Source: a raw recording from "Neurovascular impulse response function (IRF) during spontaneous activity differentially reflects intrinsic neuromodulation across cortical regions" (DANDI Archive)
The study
The authors image dorsal cortex of awake, head-fixed mice during spontaneous activity and ask how neuronal activity, haemoglobin changes and release of noradrenaline or acetylcholine relate, while tracking pupil, whisking and body movement.

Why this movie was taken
It is one of many resting-state recordings, not chosen for an event; no stimulus or drug is given. The male Thy1-jRGECO1a mouse has a window over one hemisphere and an implanted electrode array, whose edges may show. Anterior is up, though the picture may be rotated or mirrored. Left: population neuronal calcium (jRGECO1a). Middle: acetylcholine (GRAB-ACh). Right: total haemoglobin (blood volume). All show the same field as change from each pixel's clip median: brighter is more, darker is less; black is outside exposed cortex. The clip lasts 54 s (181 frames, 0.3 s apart). Calcium uses every third 10 Hz frame; the other panels use every sixth, with one interpolated between. Fluorescence was corrected for haemoglobin absorption, but vessel artefacts can remain; motion and bleaching were not corrected for this clip. Frames are smoothed and single cells are not resolved. Spatial scale is not recorded.

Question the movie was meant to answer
How do calcium, acetylcholine and blood volume vary over space and time at rest, and does their relationship depend on neuromodulation and arousal?

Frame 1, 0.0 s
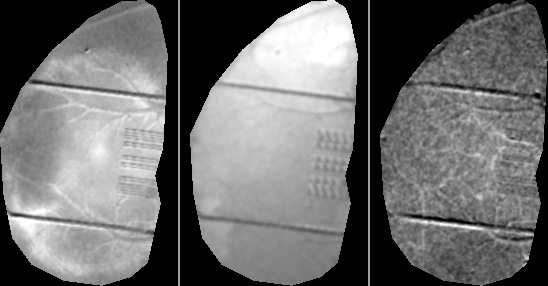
The dorsal cortex of one awake hemisphere is being followed through three linked systems. Thy1-expressing excitatory neurons carry jRGECO1a, which brightens as spiking raises their calcium. Basal forebrain axons release acetylcholine, which GRAB-ACh reports outside the cells. Pial and parenchymal vessels set total haemoglobin. In other work, local firing dilates arterioles, so blood volume rises about a second or more later, while arousal drives cholinergic and noradrenergic release that can alter both firing and vessel tone. With no stimulus, the clip tests how these systems covary on their own.

At this moment the cortex is regionally uneven. Calcium is above its clip median in central to medial cortex and along the posterolateral margin, but lower in mid-lateral cortex and at the frontal pole, so neuronal populations are not uniformly active. Acetylcholine signal is elevated most strongly in frontal cortex, just where calcium is modest, and more weakly behind. That could mean recent, frontally weighted release, perhaps with arousal, but uncorrected bleaching would also make an opening frame bright. Blood volume lies near its median in frontal and posterior tissue but is already raised in central-medial tissue and its fine vessels, so dilation has probably begun there. Paired bright and dark edges along the implant suggest small brain displacement, so vessel-shaped calcium signal is probably not neuronal.

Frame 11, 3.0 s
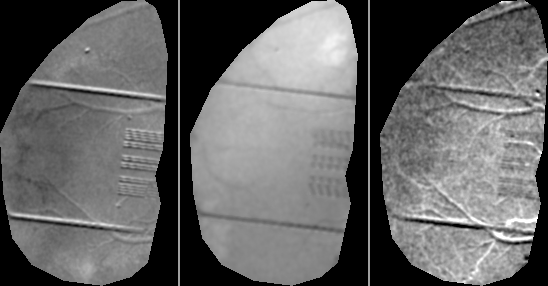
Cortical excitatory populations fire in a broad burst that then breaks off, and blood volume rises behind it, peaking more than a second later. jRGECO1a calcium is strongest at 0.3 s across central, medial and posterior cortex, reaching about 9% above its median centrally. It dips at 0.9 s but stays raised until 2.4 s, while posterior, probably visual, cortex peaks later, near 1.5 s. Activity then collapses in all these areas between 2.4 and 3.0 s, leaving calcium low and nearly uniform, so they peak at different times but switch off almost together.

Total haemoglobin climbs along branching surface vessels and in central-medial tissue from 0.3 s, peaks near 1.5 to 1.8 s and then recedes, which probably reflects arteriolar dilation. Its lag of 1.2 to 1.5 s fits neurovascular coupling, but blood volume was already raised before the peak of firing, so earlier activity or arousal probably contributed. Recorded body movement averages about four times its median over the first 2 s and then drops to its resting level, so this looks like a movement-linked bout.

Frontal acetylcholine signal holds until about 2.4 s, then shrinks to a medial patch. That late drop makes smooth bleaching alone less likely and suggests waning release as the movement ends. Dark vessels in the acetylcholine signal are probably residual haemoglobin absorption, while edge reversals at 3.0 s indicate brain displacement.

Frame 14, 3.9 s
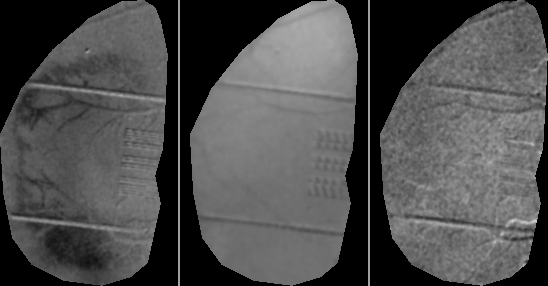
Excitatory populations now quieten area by area. In posterior cortex, probably visual areas, jRGECO1a calcium drops within 0.3 s of the last note, is lowest at 3.6 s and has only slightly recovered by 3.9 s. Central and lateral cortex brighten weakly at 3.3 to 3.6 s, then dim as a second low-calcium band forms in frontolateral cortex. Blood volume does not rise in the posterior patch, so absorption is an unlikely cause. Reduced excitatory drive or local inhibition could produce this lull, as in synchronised cortical down-states, but the movie cannot separate them. The dark lateral vessels in calcium at 3.9 s are more likely artefact than neuronal.

Acetylcholine signal falls across the hemisphere, and the medial frontal patch is gone by 3.6 s, consistent with waning release and perhaps arousal, though frontal cortex remains highest. Surface vessels fade toward median blood volume, probably still following the earlier burst, as this new calcium drop is too recent to explain it.

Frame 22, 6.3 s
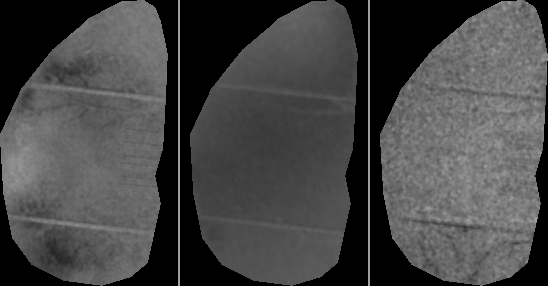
Acetylcholine tone keeps draining from the dorsal cortex while excitatory populations move through brief, local lulls. GRAB-ACh falls fairly steadily from 3.9 s, passing below its clip median almost everywhere and becoming lowest in central cortex by 6.3 s. A steady bleach would cross its own median only midway through the clip, so reduced cholinergic release, with clearance and slow sensor unbinding, is more likely. Recorded body movement stays at or below its median here, so the animal is quiet, although its pupil hardly changes.

Posterior jRGECO1a calcium recovers by 4.8 s, dips weakly at 5.1 s, then drops strongly again at 5.7 s and is partly restored at 6.3 s. The frontolateral lull deepens at 5.1 to 5.4 s and then shrinks, while lateral cortex brightens weakly at 6.3 s. Such separate timing suggests local circuit dynamics, perhaps freed by low acetylcholine. Low calcium means only reduced activity, not silence.

Blood volume stays slightly above its median with no matching patches; bright vessel edges at 4.8 s are probably displacement. These lulls may be too brief to constrict vessels measurably.

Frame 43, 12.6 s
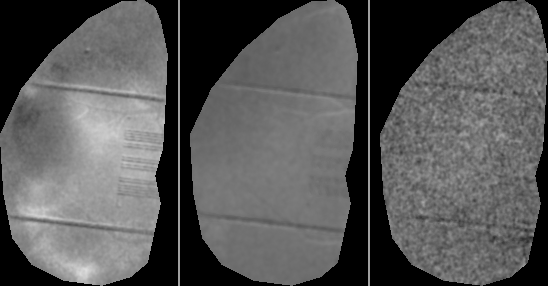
Acetylcholine tone reaches its lowest point so far, then rebounds within about 1.2 s as cortical firing strengthens. GRAB-ACh bottoms at 9.0 s in central cortex but drifts down until 11.4 s in frontal cortex, then rises everywhere to slightly above its median by 12.6 s. Bleaching cannot reverse, so renewed basal forebrain release is likely. Frontal cortex has swung from highest to lowest, suggesting the strongest cholinergic modulation there. Recorded body movement nearly triples and whisking doubles in the 2 s from 12 s, with no pupil change, so a movement-linked shift in state is likely.

Before the rebound, lulls alternate: posterior calcium recovers by 7.2 s and drops repeatedly from 8.7 to 10.5 s, while lateral cortex flares at 9.6 and 10.5 s. At 11.7 s frontolateral neurons flare as posterior ones dip again. By 12.0 s central, medial and posterior populations switch on together and stay active to 12.6 s, leaving the lateral patch low. Implant edges reverse about every 2 s even while the animal is still, which looks more like breathing than bouts of movement.

Blood volume shows no widespread rise yet, as expected if vessels lag. Small posterior dips at 7.2 and 10.8 s follow posterior lulls but are shared with central tissue, so a vascular echo of those lulls is only possible.

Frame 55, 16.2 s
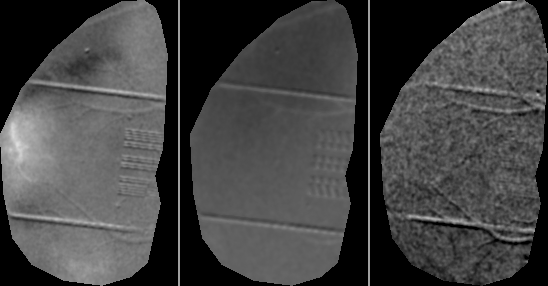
The broad firing that began at 12.0 s is followed by a brief rise in blood volume, supporting the lag suggested earlier. Total haemoglobin brightens through posterior and central-medial tissue and along branching vessels, peaking at 13.2 s, about 1.2 s after central firing switched on. It recedes by 14.4 s and is below its median by 15.6 s, lowest posteriorly. Arterioles probably dilated and then recoiled, helped by reduced drive as posterior calcium faded after 13.2 s to lulls at 14.1 to 14.4 and 15.3 s. Implant edges keep reversing regularly, so some vessel outlines are displacement.

The acetylcholine rebound is short-lived: GRAB-ACh peaks near 14.4 s, then drops quickly, especially in frontal cortex, implying a pulse of release rather than sustained arousal.

Excitatory activity becomes local again. Frontal calcium rises at 13.8 s, frontolateral cortex flares at 15.0 and 15.9 s and is suppressed by 16.2 s as lateral cortex, low at 15.6 s, becomes strongly active. This lateral flare arises while acetylcholine falls, so it needs no matching cholinergic surge. Its diffuse spread looks neuronal, but the bright vessel within it is probably artefact.

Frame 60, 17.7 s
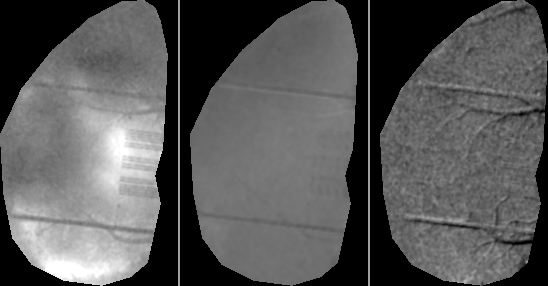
Cortical activity passes from lateral and frontal populations to medial and posterior ones as acetylcholine recovers. The lateral jRGECO1a flare shrinks toward its anterior edge at 16.5 s while a frontal band briefly brightens. By 16.8 s both have ended, and frontolateral calcium is strongly depressed, easing after 17.1 s. The sharp dark branches there are probably vessel artefact, but the diffuse drop looks neuronal.

Medial and posterior populations then activate abruptly by 17.4 s, and by 17.7 s firing concentrates in posterior, probably visual, cortex and medial cortex, possibly retrosplenial, while lateral cortex stays low.

GRAB-ACh is lowest frontally at 16.8 s, then climbs past its median across the hemisphere by 17.7 s. As at 12.0 to 12.6 s, broad firing accompanies renewed release. Recorded body movement from 16 to 18 s is about twice its median, so a movement-linked state shift is plausible, though 2 s averages cannot show which came first. Parenchymal blood volume recovers toward median, with no clear rise over the new foci. That fits a vascular lag; the dark medial vessel outlines may be displacement.

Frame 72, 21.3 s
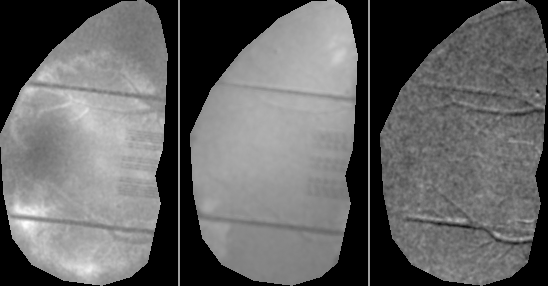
Posterior and medial neurons end their burst, and vessels over much the same tissue fill about a second later, strengthening the case for neurovascular coupling. jRGECO1a calcium has largely faded centrally by 18.3 s but lingers posteriorly to 18.6 s. Total haemoglobin rises along branching vessels, peaks near 18.6 s, about 1.2 s after the onset of firing, and fades by 19.8 s, leaving central parenchyma slightly below median. Probably, arterioles dilate and then recoil. Posterior cortex then flickers through weak lulls at 19.5 to 19.8 and 20.4 s, possibly through inhibition or reduced excitatory drive.

Acetylcholine comes in two pulses. GRAB-ACh peaks near 18.6 s, sinks by 19.8 s while staying above its median, then climbs higher to a plateau by 21.0 s, strongest in medial frontal cortex. Posterolateral calcium recovers by 20.1 s, and most cortex behind the frontal pole is active by 20.7 s. Recorded body movement is again well above its median from 20 s, so renewed movement-linked cholinergic release is likely, but which signal leads is unresolved. Mid-lateral neurons nevertheless dip by 21.3 s, so high acetylcholine does not impose uniform firing. Blood volume has only begun to rise; bright calcium vessels are probably residual haemoglobin artefact.

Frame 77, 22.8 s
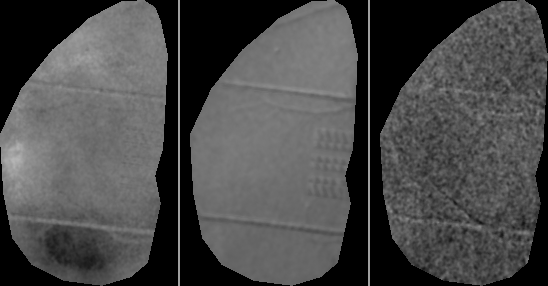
The broad active state collapses as acetylcholine release wanes, and the cortex returns to local lulls and flares. jRGECO1a calcium fades across central, medial and posterolateral populations, nearing its median by 22.2 s. GRAB-ACh holds until 21.6 s, then falls everywhere, losing about two-thirds of its height by 22.8 s while still slightly above median, so this was another pulse of release lasting seconds. Body movement drops back to its resting level from 22 s, which fits. Posterior neurons dim slightly near the margin at 22.2 to 22.5 s, then drop abruptly by 22.8 s in a compact oval patch, probably within visual cortex, while lateral-edge neurons become active. With no matching patch in acetylcholine or blood volume, a local circuit down-state is the likely cause.

The expected vascular rise comes on time but is small. Total haemoglobin in central-medial tissue peaks near 21.6 s, about 0.9 s after the burst at 20.7 s, yet rises only about a third as much as after the weaker bursts at 12.0 and 17.4 s. It then drops below median by 22.2 to 22.5 s, especially laterally. The delay thus holds while the size of the response changes. Vessels not yet recovered from the previous dilation, or arousal-linked noradrenaline, thought to help set vessel tone (PMC4922613), may limit it.

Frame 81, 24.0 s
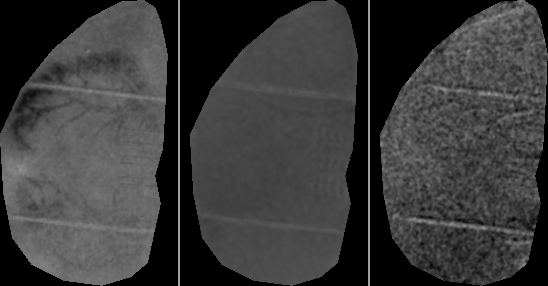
Acetylcholine tone drains below its median across the hemisphere, while excitatory populations go through separate local lulls. GRAB-ACh falls almost uniformly from 22.8 to 24.0 s, consistent with reduced release and clearance after the last pulse. Bleaching would be too slow to explain it.

Posterior, probably visual, neurons partly recover at 23.4 s, are most suppressed at 23.7 s and return near median by 24.0 s. This repeated rapid release suggests synchronised down-states, perhaps a delta-range rhythm, although 0.3 s sampling could hide or alias faster cycles, such as the bouts near 5 Hz seen in visual cortex of awake mice (PMC12894671). The lateral-edge flare shrinks to a remnant as a frontolateral lull appears at 23.4 s and deepens into an arc by 24.0 s; a smaller posterolateral lull emerges from 23.7 s. Their diffuse parts look neuronal, while the sharp dark branches are probably vessel artefact or movement.

Blood volume stays slightly low in frontal and lateral tissue but falls further in posterior and central-medial tissue. That could be a lagged response to the posterior lull, or recoil after the active state, as the fall extends beyond the tissue that was suppressed.

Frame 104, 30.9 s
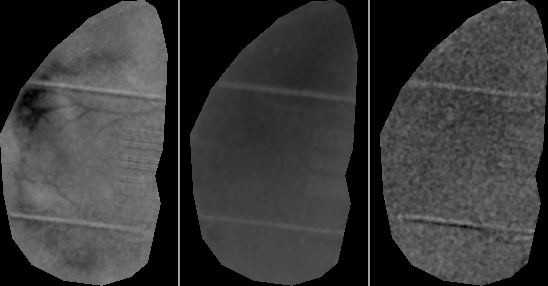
A few seconds of partial recovery give way to the deepest, most widespread lull so far. The frontolateral lull is strongest at 24.9 s, just as GRAB-ACh turns upward; it nears its median by 25.2 s, when posterolateral neurons flare. By 26.4 s, jRGECO1a calcium is modestly raised across most of the cortex as the frontolateral lull has lifted. Blood volume is also higher from 25.2 to 26.4 s, then recedes. Recorded body movement and whisking are above their medians from 24 to 26 s, so a brief arousal bout is plausible.

Activity becomes local in lateral cortex from 27.6 s, peaks there at 28.2 s and fades by 28.5 s. Within the next 0.3 s, lateral, posterolateral and medial frontal populations collapse, joined by frontolateral cortex at 29.1 s and posterior cortex by 29.4 s. This suppression, resembling a broad down-state, lasts nearly 2 s, to 30.6 s; the sharp branches within it are probably vessel artefact. Most tissue recovers by 30.9 s, leaving a lateral remnant and a weak posterior lull. The animal is still throughout.

The lull starts while acetylcholine is still near its median, and GRAB-ACh falls only afterwards, most in frontal and central cortex, so a cholinergic trough did not trigger it. Blood volume drops at the same moment as calcium, at 28.8 s, too soon for a vascular response to the lull, so it may reflect earlier waning drive or arousal.

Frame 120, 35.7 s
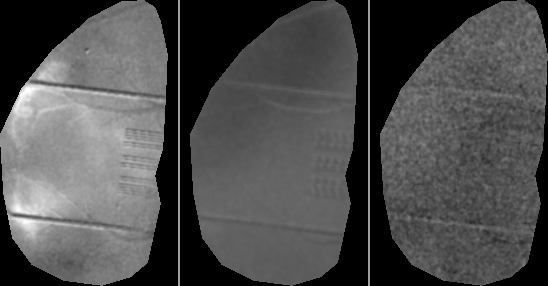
Acetylcholine tone sinks to its deepest trough so far, then rebounds after excitatory populations have already begun to flare. GRAB-ACh falls until about 34.2 s, most in frontal and central cortex and least posteriorly. It has begun to lift by 34.8 s; by 35.7 s central and posterior cortex are at their median, while frontal cortex is still clearly below. Recorded body movement rises from its resting level to about twice the median over these last 2 s, so movement-linked release is plausible.

During the decline, jRGECO1a lulls come and go along frontolateral and lateral cortex. Frontolateral neurons are suppressed at 31.2 s, recover by 31.8 s and are suppressed again at 32.7 to 33.0 s; the lateral lull persists to 33.3 s, joined by a posterior one. Lateral neurons, possibly somatosensory, flare from 33.6 s and most intensely at 34.2 s, perhaps rebounding from a down-state. Activity moves to a frontolateral arc by 34.8 s, spreads to central-medial cortex by 35.4 s and includes posterolateral cortex by 35.7 s. Because the flare begins before the cholinergic minimum, this release pulse did not trigger it.

Blood volume rises slightly by 34.8 s, frontally and laterally, but falls across the hemisphere at 35.4 s, lowest in central-medial tissue. The lateral flare therefore brings no lasting local filling.

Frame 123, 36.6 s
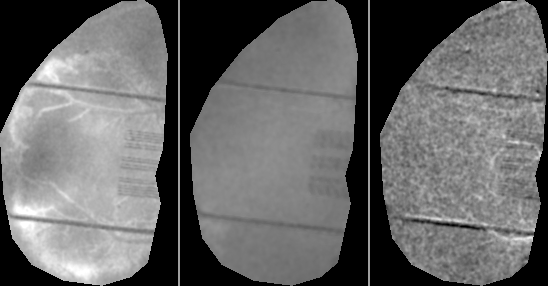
Acetylcholine release spreads into frontal cortex while excitatory populations shift from local flares towards a broader active state. GRAB-ACh rises over about 0.9 s from near its median to clearly above it, with frontal cortex climbing fastest but still lower than central cortex at 36.6 s.

Frontolateral jRGECO1a activity extends into an arc across anterior cortex by 36.3 s. Posterolateral neurons quieten from 36.0 s and a posterior lull deepens to 36.3 s, then both areas activate abruptly by 36.6 s, probably as visual cortex leaves a down-state. A mid-lateral patch, possibly somatosensory, stays less active than its surroundings from 36.0 s, so rising acetylcholine accompanies this activation without making it uniform. Sharp bright vessels in calcium are probably artefact.

Blood volume rises by 36.0 s and further by 36.6 s, most in the previously low central-medial tissue, before the posterior activation could have driven it. Central-medial neurons had fired about 1.2 s earlier, at 35.4 s, so this fits the usual lag, with the concurrent arousal as a possible helper; its vessel and implant outlines at 36.6 s suggest displacement too.

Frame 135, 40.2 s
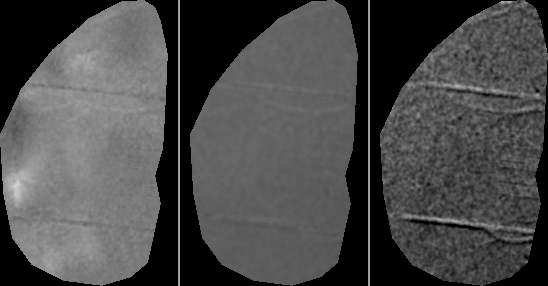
The broad active state peaks and breaks up, while blood volume falls even where neurons keep firing. Excitatory populations in anterior, medial and posterior cortex stay active at 37.2 s, when acetylcholine peaks well above its median. By 37.8 s posterior and central activity has faded, although frontolateral neurons still fire strongly. Total haemoglobin is already falling and is lowest across the hemisphere at 38.4 s. Fading central drive explains part of this, but posterior neurons were active until 37.2 s and frontolateral ones longer. Recoil from the previous filling or arousal-linked noradrenergic constriction could override local dilation, but noradrenaline is not shown; displacement at 38.4 s makes the dark vessel outlines unreliable.

A second brief burst follows. Central-medial and posterior neurons fire together at 38.7 s, GRAB-ACh dips at 38.4 s and recovers by 39.0 s, and blood volume recovers to about its median by 39.6 s, about 0.9 s after the burst, before dipping again. GRAB-ACh then drains back to about its median by 40.2 s, suggesting two closely spaced release pulses; recorded body movement stays above its median through 40 s. Central-lateral neurons are less active than their neighbours at 39.0 s despite high acetylcholine, so release does not make firing uniform. Lateral neurons are active by 39.6 s, leaving a posterolateral focus at 40.2 s beside a lateral lull.

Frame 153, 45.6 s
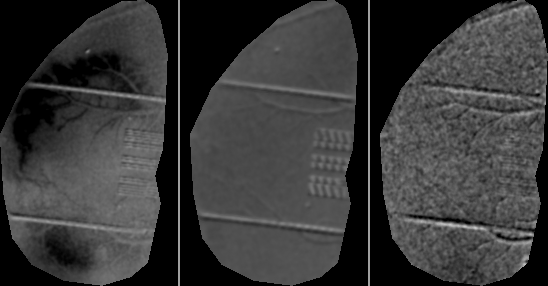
Acetylcholine release gives another short pulse with a broad burst of firing, and as it wanes excitatory populations drop into repeated, deep local lulls. Frontolateral neurons dip weakly at 40.8 s and posterior neurons at 41.1 s, and both recover by 42.0 s. Central and medial populations then activate abruptly at 42.3 s. GRAB-ACh climbs above its median to a peak at 43.2 s, and blood volume peaks then too, about 0.9 s after the burst. Recorded body movement and whisking are raised from 42 to 44 s, so this is probably another movement-linked bout. GRAB-ACh falls back by 44.4 s, levels briefly and is lower still by 45.6 s.

Frontolateral neurons flare in an arc at 43.8 s. At 44.1 s it is posterior, probably visual, cortex that collapses; it flares by 44.4 s while medial frontal cortex dims, and collapses again at 45.0 s. Frontolateral and lateral jRGECO1a calcium drops from 45.0 s and is deepest at 45.6 s, when posterior cortex is low as well. The cortex between is much less affected. The posterior area thus starts first and cycles on its own, so separate local down-states that overlap are more likely than one shared loss of drive. The animal is still by now. The dark branches are probably vessel artefact.

Blood volume falls from 43.2 to 44.4 s and has no patch matching the new lulls, which may be too recent.

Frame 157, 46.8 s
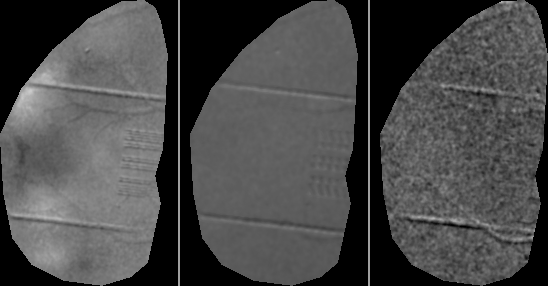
Frontolateral excitatory populations cycle in and out of a down-state-like lull rather than recovering once. Their jRGECO1a calcium recovers by about half at 45.9 s, collapses again over much of the same tissue at 46.2 s and lifts by 46.5 s. This roughly 0.6 s repeat would fit a delta-range rhythm, but it sits at the sampling limit, so a faster rhythm could be aliased. The posterior lull is mostly gone by 45.9 s and does not return, so the two areas are not locked together.

Lateral neurons, possibly somatosensory, flare during the second lull. Central-medial neurons activate at 46.5 s; by 46.8 s lateral neurons are suppressed, while the frontolateral margin and posterolateral cortex become active. Such rapid exchange favours local excitation and inhibition.

GRAB-ACh dips further by 46.2 s, mainly frontally and centrally, then returns near its median by 46.8 s. Renewed release thus accompanies the easing lull, but which leads is unresolved; recorded body movement is above its median from 46 s. Blood volume shows no matching patches and stays slightly below median.

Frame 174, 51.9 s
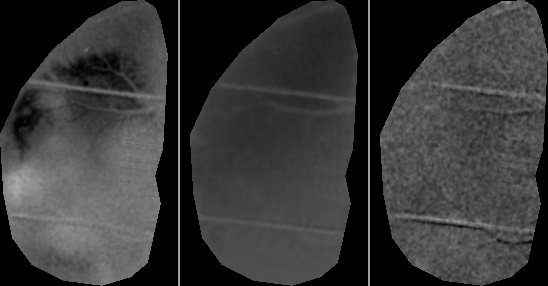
Lateral and frontolateral excitatory populations alternate between flares and lulls, ending in a deep frontolateral collapse as acetylcholine wanes. A posterior lull at 47.1 s is followed by a lateral flare at 47.7 s and weak frontolateral and posterior lulls, and activity is nearly even at 49.2 s. Central-medial and posterior neurons then activate together at 49.5 s, just as GRAB-ACh rises.

Frontolateral and lateral-edge jRGECO1a calcium flares at 50.1 s, and at 50.7 s lateral neurons, possibly somatosensory, give the strongest flare so far, about 9% above median. It is gone by 51.0 s as activity appears in medial frontal cortex. A frontolateral arc drops at 51.3 s, recovers at 51.6 s and collapses deeply with the lateral cortex at 51.9 s. Tissue between them is partly spared and cortex just behind stays active, so local inhibition or recurrent fatigue is more likely than global loss of drive. The pale vessels crossing this lull probably mark tissue without labelled neurons, or residual artefact.

GRAB-ACh falls by 49.2 s, most frontally and centrally, rebounds just past its median at 49.8 s, then declines, so the great lateral flare comes after the pulse has passed. Blood volume dips at 48.6 to 49.2 s and recovers by 50.4 s, about 0.9 s after the central-medial burst, which fits neurovascular coupling; it does not rise after the lateral flare.

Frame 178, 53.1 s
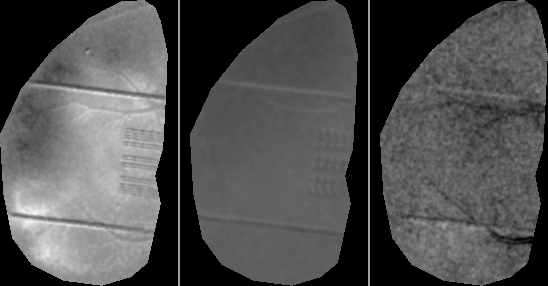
Excitatory populations leave the frontolateral down-state before acetylcholine rebounds, so renewed release probably did not end it, although the slower sensor and 0.6 s sampling limit this ordering. By 52.2 s the frontolateral arc has recovered and holds a small active focus, while GRAB-ACh is at its local minimum in frontal and central cortex. Lateral and medial frontal neurons flare together at 52.5 s, perhaps through linked somatosensory and motor circuits. Lateral jRGECO1a calcium then falls by 52.8 s and stays low at 53.1 s, whereas the medial frontal activity fades more slowly.

GRAB-ACh climbs to about its median in central and posterior cortex by 53.1 s, with frontal cortex still below, as central, medial and posterolateral populations become active around the lateral lull. Recorded body movement from 52 s is about three times its median, making another movement-linked release pulse plausible. As before, release accompanies broad activity without preventing local suppression.

Blood volume is lowest at 52.2 s, especially centrally, and is back near its median by 53.1 s, already slightly above it posteriorly. The dark vessel outlines may partly be displacement.

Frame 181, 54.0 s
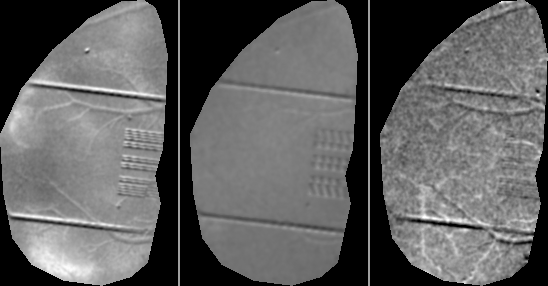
Acetylcholine release recovers across the hemisphere as local excitatory activity continues, and vessels fill. GRAB-ACh passes its median by 53.4 s and is clearly above it everywhere by 54.0 s, while body movement is raised.

The lateral lull largely lifts by 53.4 s. Neurons along the lateral edge, possibly somatosensory, flare in a crescent at 53.7 s beside less active tissue just behind, while posterior, probably visual, neurons fire strongly. By 54.0 s the crescent is fading and central and medial calcium has dimmed, but posterior activity persists. Acetylcholine is still rising, so release again does not sustain uniform firing.

Total haemoglobin rises from 53.4 s and is above its median across most tissue by 54.0 s, most in posterior cortex and notably along posterolateral vessels near cortex active since 53.1 s. That fits arteriolar dilation with a lag of up to a second, although the movement bout may contribute and reversed implant edges show some displacement. The matching bright vessels in calcium are probably haemoglobin-correction or motion artefact.

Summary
Excitatory neurons, acetylcholine and cortical vessels varied together only partly, and on different scales. jRGECO1a calcium changed fastest and most locally. Patches of cortex flared or quietened within 0.3 to 1 s, including intense lateral flares at 34.2 and 50.7 s, frontolateral lulls at 24.9, 45.6 and 51.9 s, posterior lulls at 22.8, 44.1 and 45.0 s, and a broad lull lasting nearly 2 s from 28.8 s. Central-medial and posterior cortex fired together in brief bursts, including 0.3, 12.0, 17.4, 20.7, 36.6, 38.7, 42.3 and 49.5 s.

GRAB-ACh instead rose and fell across the whole hemisphere over seconds, with swings more than twice as large frontally as posteriorly. It was high at the start, low from 9.0 to 11.4 s, peaked near 14.4, 18.6, 21.0 to 21.6, 37.2, 39.0 and 43.2 s, reached its deepest trough at 34.2 s and ended above its median. It tended to rise in periods when recorded body movement was high, so movement-linked basal forebrain release is the likely cause, as cholinergic axons follow movement in other work (PMC10238096). Pupil size hardly changed.

Blood volume rose about 0.9 to 1.2 s after most central-medial bursts (13.2, 18.6, 39.6, 43.2, 50.4 s), probably through arteriolar dilation, by very different amounts. It fell to 38.4 s although posterior neurons had fired until 37.2 s.

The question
The movie answers partly. Calcium is local and fast, acetylcholine broad and slower. High or rising acetylcholine often accompanied broad firing (20.7 to 21.3, 36.6 to 37.2 s), and most deep lulls began as it fell, but the longest began near its median (28.8 s) and strong lateral flares arose while it was low or falling (16.2, 34.2, 50.7 s). Coupling depended on place: blood volume followed central-medial bursts but not frontolateral or lateral flares. Its delay was steady and its size variable. Whether neuromodulation sets that size remains open: noradrenaline is not shown, behaviour is averaged over 2 s, and episodes are few. Implant edges reversed about every 2 s throughout, unrelated to recorded movement, so they probably reflect breathing rather than arousal, and they contaminate vessel outlines.

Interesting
1. Lulls recur in the same frontolateral arc and posterior oval, mostly while the animal is still: of the image frames with strong lulls, 15 of 20 frontolateral and 14 of 16 posterior fall in 2 s periods with movement at or below its median, which make up 10 of 27. They could be local, sleep-like down-states. Full sleep is less likely, as it raises blood volume in head-fixed mice (PMC7758068) and here blood volume was often low. I am fairly sure of the recurrence, also present in another recording of this mouse, less of the mechanism. The implanted electrodes, if they sample this tissue, could test for spiking pauses and slow waves; faster imaging would exclude aliasing.

2. Central-medial bursts were followed by a mean rise of about 0.4 uM in local blood volume, frontolateral flares by none. The rise per unit calcium was smaller when acetylcholine and blood volume were already high. Vessels near their ceiling or recovering, or neuromodulatory constriction, could explain this. Confidence is low to moderate from about twelve bursts; in another recording of this mouse the first trend was clear, the second weaker. More bursts matched for starting blood volume, with noradrenaline imaging or receptor block, would test it.

3. Frontal acetylcholine swings more than posterior (0.0, 16.8, 34.2 s), perhaps through denser or more excitable cholinergic input. Confidence is moderate; uneven sensor expression and bleaching could contribute. A ligand-insensitive sensor and axonal calcium imaging would separate these.

